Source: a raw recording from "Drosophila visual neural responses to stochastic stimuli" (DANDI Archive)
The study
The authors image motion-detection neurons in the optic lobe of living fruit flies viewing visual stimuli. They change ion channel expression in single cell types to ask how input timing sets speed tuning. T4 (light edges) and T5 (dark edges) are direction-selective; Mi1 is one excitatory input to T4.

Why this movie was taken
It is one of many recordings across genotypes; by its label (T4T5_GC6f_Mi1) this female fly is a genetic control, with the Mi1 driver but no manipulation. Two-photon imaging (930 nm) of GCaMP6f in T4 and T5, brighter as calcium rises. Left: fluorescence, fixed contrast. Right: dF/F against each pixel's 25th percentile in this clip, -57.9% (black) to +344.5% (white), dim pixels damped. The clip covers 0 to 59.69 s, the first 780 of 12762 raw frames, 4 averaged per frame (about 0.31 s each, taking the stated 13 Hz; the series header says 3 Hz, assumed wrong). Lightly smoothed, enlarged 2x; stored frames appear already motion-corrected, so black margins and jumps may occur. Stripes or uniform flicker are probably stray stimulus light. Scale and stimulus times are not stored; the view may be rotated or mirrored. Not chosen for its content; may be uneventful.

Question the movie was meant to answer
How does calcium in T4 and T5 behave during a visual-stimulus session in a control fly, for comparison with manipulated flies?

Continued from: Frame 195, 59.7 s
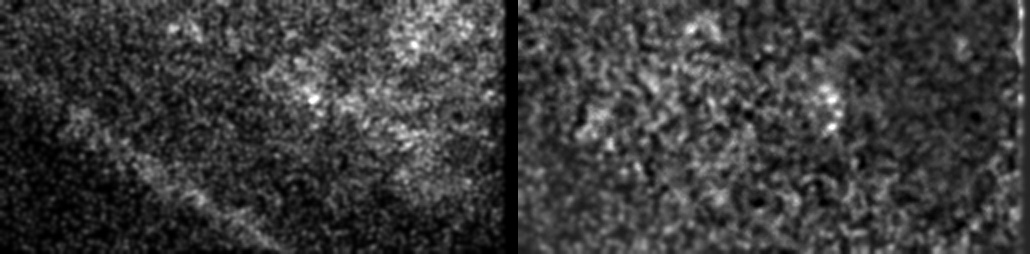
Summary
T4 and T5 compute motion direction by comparing inputs from neighbouring points in visual space. From other work, T4 answers moving light edges and T5 dark ones (PMC5582866), and T4 receives excitation from Mi1 among others (PMC5435463). Calcium, reported by GCaMP6f, rises when these cells are driven.

Here stray light, probably from the display, rose from about 8.6, 32.6 and 57 s and fell from about 20 and 44.5 s, a cycle of about 24 s with steady bright and dark stretches between. Clear responses came only while it was changing. Small groups beside the brighter neuropil or in the weakly labelled tissue were strongly active from about 11.7, 23.4, 33.8 and 46.5 s, each site for roughly 1 to 2 s. Activity passed away from the narrow band in the first two events and toward it in the next two, with weaker late sites near the band at 36.0 to 37.5 and 48.9 to 49.8 s. The narrow band brightened by about 40 to 70% at its peaks near 11 and 35 s, and by up to 40% at the end, but not while the light fell. A fifth response, cut off by the clip's end, began at the first event's site 48.0 s after it.

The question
Partly. In this control fly, T4/T5 calcium was strongly raised only in small clusters, which rose within about 0.3 to 0.6 s and returned toward baseline within about 2 s as activity moved on. The narrow band gave weaker, longer rises along much of its length, only as light increased. Steady light or darkness left the cells quiet. Other flies of the same dataset, controls and one with Mi4 blocked, show bursts at similar times, so a shared stimulus sequence is the likely drive. The clearest frames are 11.7 to 12.6, 23.4 to 25.2, 34.2 to 35.1 and 46.8 s; 15.1 and 45.2 s show quiet on a bright plateau, 0.0 and 30.5 s in darkness.

The movie cannot give direction or speed tuning or identify cells for certain, because the stimulus record and cell labels are missing. Noise may hide weak responses. One minute from one control fly supports no quantitative comparison with manipulated flies.

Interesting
Responses coincide with rising or falling light and the path reverses after two events. This would be explained by a bright then a dark edge sweeping one way, then both sweeping the other way, with the sequence repeating after 48 s. Confidence that the activity is visually driven is high, in moving edges as the cause moderate. Aligning the recording to the stimulus log would test it.

The narrow band responds to brightening and not to dimming. It may be the T4 dendrite layer of the innermost medulla, or another mainly T4 compartment; movement in depth would have to match every brightening to imitate this. Confidence in the ON preference is moderate to high, in the anatomy low to moderate. A T4-only driver, layer markers and a calcium-insensitive label would test it.

Processes near the main cluster answer both brightening and dimming sweeps. T4 and T5 terminals lie side by side in the lobula plate, so both types may be present there. Confidence is low to moderate, since single terminals are not resolved. Labelling T4 and T5 separately would settle it.

